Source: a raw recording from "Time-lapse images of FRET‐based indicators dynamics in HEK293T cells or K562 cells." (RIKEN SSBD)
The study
Clustered protocadherins are cell-surface adhesion proteins involved in neuronal self-recognition. The authors test FRET indicators of protocadherin binding between cells, comparing original with optimized linkers and matched with mismatched pairs.

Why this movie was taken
It is one of several recordings of the matched γB2 pair with optimized linkers. Two separately transfected live HEK293T populations were mixed and imaged 24 h later: one expresses mouse γB2 with the donor mTurquoise2 in EC1, the other γB2 with the acceptor Venus in EC5, both lacking the intracellular domain. Confocal close-up of a cell-cell contact, 60x, one plane. Both panels show the same 27.6 x 7.2 µm field: top, cyan, donor (405 nm excitation); bottom, yellow, acceptor excited directly at 515 nm (not a FRET channel). 60 frames, about 1.04 s apart, 0 to 61.2 s; 0.046 µm per displayed pixel. Between frames 10 (9.3 s) and 11 (10.4 s) a brief 515 nm pulse was aimed at an undrawn 2.8 µm circle, centred about 20% from the left and 73% from the top of each panel, to bleach Venus. Lightly smoothed; fixed contrast per channel; no drift or fading correction.

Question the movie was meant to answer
How do the acceptor and donor signals behave inside and outside the target circle before and after the pulse?

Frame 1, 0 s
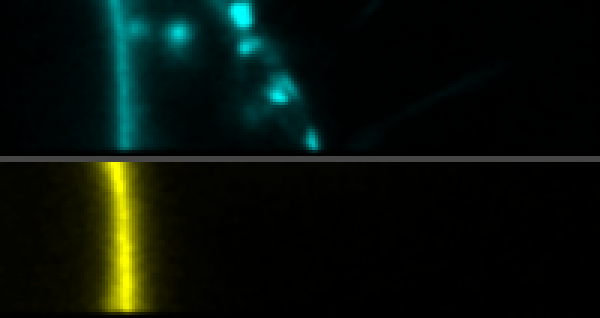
Two HEK293T cells are held together by γB2 protocadherin, which has collected where their membranes meet. γB2-mTurquoise2 from one cell and γB2-Venus from the other lie along the same line, as expected if matched molecules bind across the gap and become trapped there. In other work, clustered protocadherins bind head to tail through EC1-EC4, which would bring a donor in EC1 close to the EC5 acceptor on its partner. Venus could then take energy from excited mTurquoise2 by FRET and dim it.

The experiment will destroy Venus in a small patch of the contact. If the donor is being quenched there, it should brighten in that patch, while Venus return would report exchange or diffusion of γB2.

Before the pulse, Venus is continuous along the contact and nearly absent elsewhere in the field. The donor-expressing cell is probably on the side with the mTurquoise2 spots, which may be γB2 in secretory or endocytic compartments; the brightest follow a slanting line that could be another cell edge or an internal membrane. Lacking Venus, they make a useful no-FRET comparison. The donor is dimmer at the contact than in these spots, but local protein amount could explain that, so overlap alone does not establish FRET.

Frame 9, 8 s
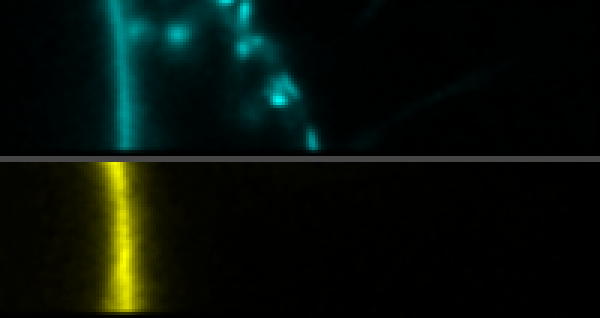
ΓB2 stays in place at the contact: both the mTurquoise2 and Venus lines keep their position, width and continuity, with no gap or local donor brightening in the target region before the pulse. That steadiness fits molecules held by binding across the membranes, but it cannot show whether individual proteins exchange. Venus dims slightly along the whole line, probably from bleaching by imaging light, so later losses must be judged against contact outside the target.

Inside the probable donor cell, some γB2-mTurquoise2 compartments are moving. The brightest body shifts by up to about a micrometre and resolves into two parts, one reaching the field edge, while the next spot changes shape. This strengthens the reading of transport vesicles or endosomes, though a single plane cannot tell splitting from two neighbours separating. The rounder spots nearest the contact barely move but dim a little, making them steadier, though imperfect, no-Venus references than the mobile ones.

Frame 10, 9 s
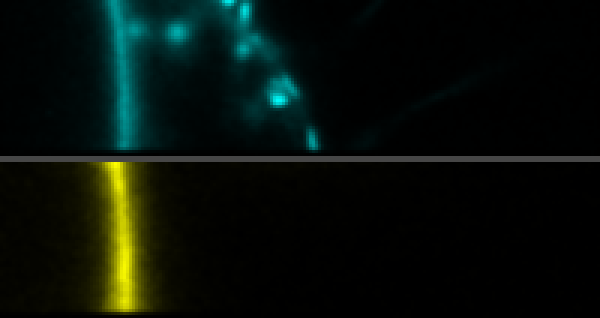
The γB2 contact did not visibly change over this last second before the pulse. mTurquoise2 and Venus still run unbroken along the same line, including through the target region, and their slight brightness differences are no larger than frame-to-frame flicker. This makes the frame a usable baseline: the patch about to be hit still holds its Venus acceptor, and its donor is no brighter than along the neighbouring contact. A donor rise confined to that patch after the pulse would therefore point to lost quenching, rather than to a trend already under way.

The γB2-mTurquoise2 compartments in the probable donor cell also stay essentially in place, and the two-part body keeps both parts. Their earlier shifts built up over several seconds, so one second of stillness does not argue against transport; it probably reflects slow or intermittent movement.

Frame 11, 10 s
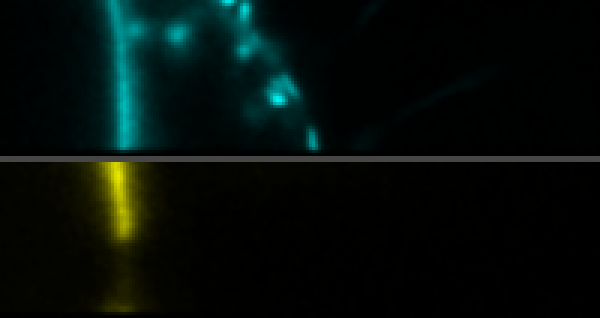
The pulse has destroyed most of the Venus on γB2 in the target patch, and mTurquoise2 there has brightened within the same second. This is the response expected if donor γB2 was bound across the gap to acceptor γB2 and losing energy to it by FRET. The donor line stays continuous and in place through the patch, so the contact itself survives and the Venus loss is bleaching, not departure of the protein. The rise is clearest along the bleached stretch, while the upper contact and the Venus-free compartments change little, which argues against a general gain in donor signal. Fresh γB2 arriving is unlikely to match the patch so quickly, but a cyan-emitting product of bleached Venus is not excluded.

The Venus edge beside the patch is still fairly sharp, so little γB2-Venus has spread in from the neighbouring contact so far. Venus just outside also dims somewhat, probably from stray pulse light.

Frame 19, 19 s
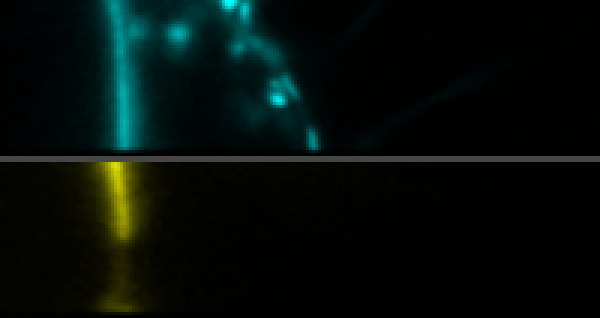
ΓB2-Venus is barely exchanging on the contact line itself: nine seconds after the pulse the line within the patch holds only about 13% of its earlier Venus, against 12% at first, and the edge with unbleached Venus above it has moved by less than 0.1 µm. A freely diffusing membrane protein would probably have spread a micrometre or more by now and blurred that edge. Because both constructs lack the intracellular domain, the hold is probably extracellular: binding across the gap, perhaps reinforced by ordered side-by-side assembly, which γB4 without its intracellular domain forms in other work (PMC11830823).

Venus does begin to return beside the line, on the acceptor cell's side, and the Venus stub at the patch's lower end also gains there, lifting the whole patch from 14% to about 19%. This is probably γB2-Venus of the acceptor cell that is not aligned with donor γB2. Venus above keeps dimming gradually, as expected from imaging light.

mTurquoise2 in the patch keeps its full rise, about a quarter above its level before the pulse. That fits continued relief from FRET, though a stable photoproduct could also persist.

In the probable donor cell, one γB2-mTurquoise2 compartment fades and shifts slightly while an adjoining curved segment becomes clearer, suggesting membrane remodelling or movement through the focal plane.

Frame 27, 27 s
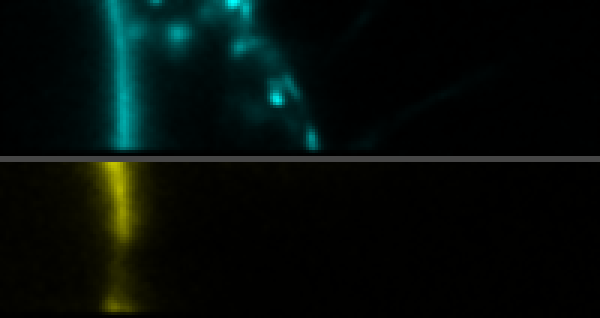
ΓB2 on the contact line remains largely immobile 17 seconds after the pulse. The line through the bleached stretch still holds only about 13–14% of its earlier Venus, and the boundary with the unbleached contact above stays in place; its contrast falls mainly because the Venus above keeps dimming under imaging light. Venus continues to gain beside the line, toward the acceptor cell, bringing the whole patch to about 22%. At its lower end this gain gathers into a compact spot roughly 0.7 µm to the acceptor cell's side. The spot could be an acceptor-cell compartment, γB2-Venus spreading in unpaired membrane, or a fold of membrane entering focus. Because it lies off the donor line, it gives little evidence that bound partners are being exchanged.

mTurquoise2 still marks the patch, with a slight decline that the upper contact and the steady round compartment roughly share. That fits donor bleaching better than renewed FRET.

In the probable donor cell, a γB2-mTurquoise2 compartment elongates and then turns back toward the fading curved segment, while a new spot appears nearer the contact. Trafficking thus probably continues while contact γB2 stays held.

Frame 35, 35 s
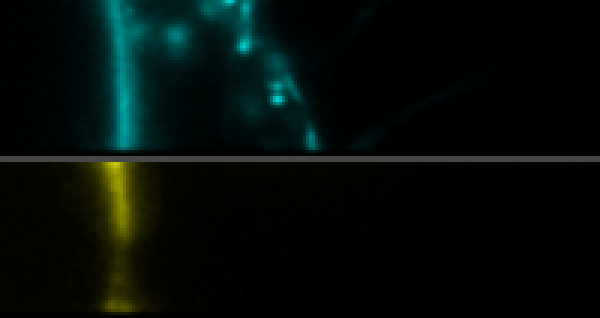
ΓB2-Venus still shows no clear exchange on the contact line 25 seconds after the pulse. The line through the patch has gained almost nothing over these eight seconds, and the upper edge holds its position, as expected if binding across the gap and side-by-side assembly keep the molecules in place. The Venus lying beside the line, toward the acceptor cell, has also nearly stopped gaining, and the spot at the lower end holds its brightness while becoming slightly broader. Whatever brought Venus there has therefore slowed, and it has not crossed onto the donor line.

mTurquoise2 remains continuous through the patch but loses about a quarter of its rise during this interval, falling 5% while the contact above falls by 1–3%. Renewed quenching could do this, but the line has not regained Venus. Donor bleaching is more likely, partly masked above the patch because fading Venus there frees donor from FRET; a decaying photoproduct is also possible.

In the probable donor cell, the elongated γB2-mTurquoise2 compartment rounds up within about three seconds and then stays put, while the bright one farther along the slanting line resolves into two adjoining spots by 34–35 s. Tubule retraction and vesicle division could do this, but so could tilting or passage through the focal plane.

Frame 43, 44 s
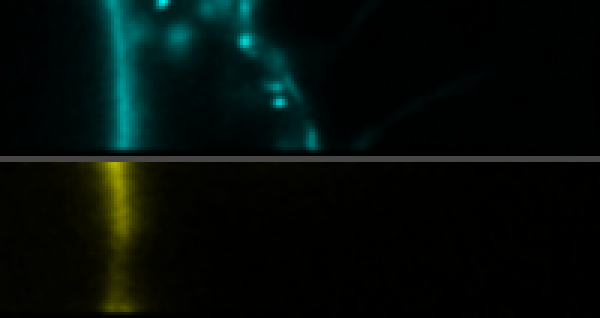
ΓB2-Venus still has not refilled the patch 34 seconds after the pulse, so exchange along the contact remains very slow. Venus above the patch keeps dimming while its boundary stays in place, so the shrinking contrast reflects imaging bleaching more than spread into the patch. The remnant below also dims slightly, giving no further support for entry from that side. mTurquoise2 in the patch hardly changes over this interval and stays about 16% above its level before the pulse, as expected if donor γB2 remains beside partners whose Venus is destroyed.

In the probable donor cell, the two adjoining γB2-mTurquoise2 spots stay resolved, about 0.7 µm apart, and the one nearer the contact's upper end stretches sideways. Their persistence over nine seconds favours two distinct compartments, or one completing division, over flicker in focus. Another bright compartment enters from the field edge near the contact, while a faint interior one fades, probably by leaving the focal plane. Vesicle traffic thus continues over seconds in which contact γB2 hardly moves.

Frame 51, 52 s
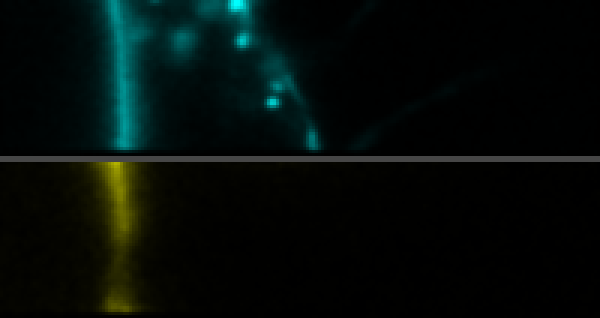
The contact still holds its γB2 in place 42 seconds after the pulse. The patch remains poor in Venus, and the unbleached stretch above it ends at nearly the same point, perhaps a little less crisply as it dims. The remnant below shows no sustained gain, so any exchange is too slow to detect here. mTurquoise2 stays continuous through the patch and about 12% above its level before the pulse, so roughly half its rise is left. The line has not regained Venus to match, which points to donor bleaching more than renewed FRET; a photoproduct still cannot be excluded.

γB2-mTurquoise2 compartments in the probable donor cell keep moving. The one that had entered near the contact leaves the field within about a second, while a brighter one enters by the slanting line and intensifies after 48 s. A small spot separates from the bright compartment on that line, moves about half a micrometre along it, then fades by 51 s, suggesting a budding carrier that left focus or merged. The two adjoining spots now draw apart, from about 0.7 to 0.9 µm, as the lower drifts inward, strengthening the case for distinct vesicles.

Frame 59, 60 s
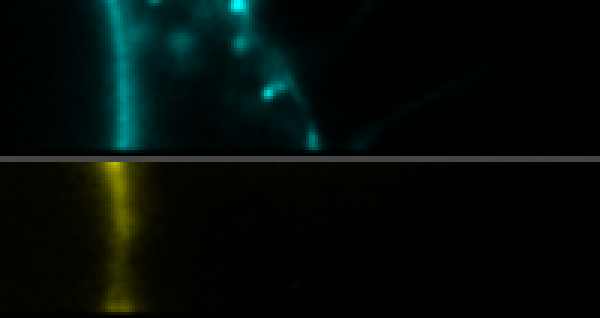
ΓB2 on the contact line has barely exchanged by 50 seconds after the pulse. The patch is still poorer in Venus than the stretch above it. The lower contrast comes mostly from that stretch dimming under imaging light; the patch itself gains no Venus in this interval, and what returned earlier still lies mainly on the acceptor cell's side of the line. mTurquoise2 remains continuous through the patch but is now only about 7% above its level before the pulse. Donor bleaching could account for this loss, since Venus on the line has hardly risen, but some renewed quenching cannot be ruled out from brightness alone. Across the recording, a fast donor rise with lasting Venus loss fits FRET between γB2 molecules bound across the gap. A mismatched pair and a test for a cyan photoproduct would be needed to establish this.

In the probable donor cell, the bright γB2-mTurquoise2 compartment just inside the slanting line drifts inward by about a quarter of a micrometre until 57 s, then steps about 0.2 µm back toward the level of its dimmer neighbour. Their spacing falls from 0.9 to 0.65 µm and the two now appear joined. They may be docking, fusing or merely overlapping, so the case for fully distinct vesicles is weaker: a thin membrane link may have persisted. The spot farther up the line fades, probably through a focus change.

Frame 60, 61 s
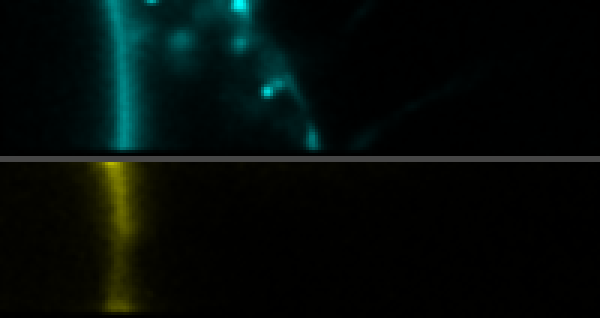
The γB2 contact did not visibly change over this last second. About 51 seconds after the pulse, the patch is still poorer in Venus than the stretch above it, and mTurquoise2 runs bright and unbroken through it. Small brightness differences along both lines are no larger than the usual frame-to-frame flicker. The recording therefore ends with the bleached γB2 partners largely unreplaced, so any exchange at this contact probably takes longer than a minute.

In the probable donor cell, the bright γB2-mTurquoise2 compartment stays beside its dimmer neighbour on the slanting line, and the two still appear joined. They have neither merged into one body nor separated again, which fits docking or a shared membrane link a little better than a chance crossing, though one second in a single plane cannot rule out overlap. The other compartments keep their places, a pause like those seen earlier between movements.

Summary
ΓB2 protocadherin from two HEK293T cells gathers where their membranes meet. mTurquoise2 and Venus share that line from 0 to 9.3 s, as expected if matched molecules bind across the gap. In the frame at 10.4 s, just after the pulse, Venus in the target stretch has fallen to about 14% and mTurquoise2 there is about 26% brighter, while the contact stays continuous. Relief of donor quenching by FRET best explains this.

The patch stays poorer in Venus than the upper contact to 61 s, and its edge moves by about 0.1 µm or less, so γB2 is held at the contact, probably by extracellular binding. Venus in the patch does return partly, to about 24% of its earlier level, mostly by 27 s. This return lies mainly about half a micrometre to the acceptor cell's side; on the line itself Venus rises only from 12% to 15%. mTurquoise2 stays raised but declines, ending about 7% above its level before the pulse.

Meanwhile γB2-mTurquoise2 compartments in the probable donor cell move, separate and rejoin over seconds, showing that membrane traffic continues beside a stable contact.

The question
The movie answers the question clearly for the immediate response and partly for what follows. Before the pulse (0–9.3 s), the donor is steady to within about 3% and Venus fades by roughly a tenth. Between 9.3 and 10.4 s, Venus collapses inside the target and the donor rises there. Outside, Venus drops by 4% far from the patch and by about a quarter at its edge, and the donor on the upper contact and in compartments changes little. From 10 to 61 s, Venus on the far upper contact fades from about 91% to 56% of its pre-pulse level, while the patch rises from 14% to 24%. Donor in the patch loses about three quarters of its rise; donor on the upper contact falls by about 8–10%. The immediate response fits FRET across the contact. A cyan photoproduct of Venus, brightening of the donor by the pulse itself (10–15% in other cyan proteins, PMC3072413) and mismatched-pair behaviour remain untested here.

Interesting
1. The Venus return is lopsided, toward the acceptor cell, with a compact spot at the patch's lower end. Recovery from a reversible dark state should raise the patch evenly, so it probably explains at most a small part. More likely, unpaired γB2-Venus, a compartment or tilted membrane of the acceptor cell fills in beside the line while bound molecules stay. I am fairly sure of the position, unsure of the cause. A z-stack, and bleaching the whole contact with and without 405 nm imaging, would separate these.

2. Bright internal compartments show mTurquoise2 but no visible Venus, and apart from that faint spot no comparable Venus compartments appear in the strip of partner cell in view. Donor-cell γB2 may be internalized without its partner, or acid may quench Venus, which is more pH-sensitive than mTurquoise2. The pattern is clear, the explanation a guess. Swapping tags, neutralizing compartments and co-labelling endosomes or secretory markers would test it.

3. Outside the patch, Venus fades substantially, yet the donor does not rise; inside, where little Venus is left to lose, the donor falls faster (about 15% against 8–10%). Donor bleaching everywhere, partly offset outside by gradual relief from FRET, would explain both without renewed quenching. My confidence is moderate; donor-only contacts and fluorescence lifetime imaging would test it.

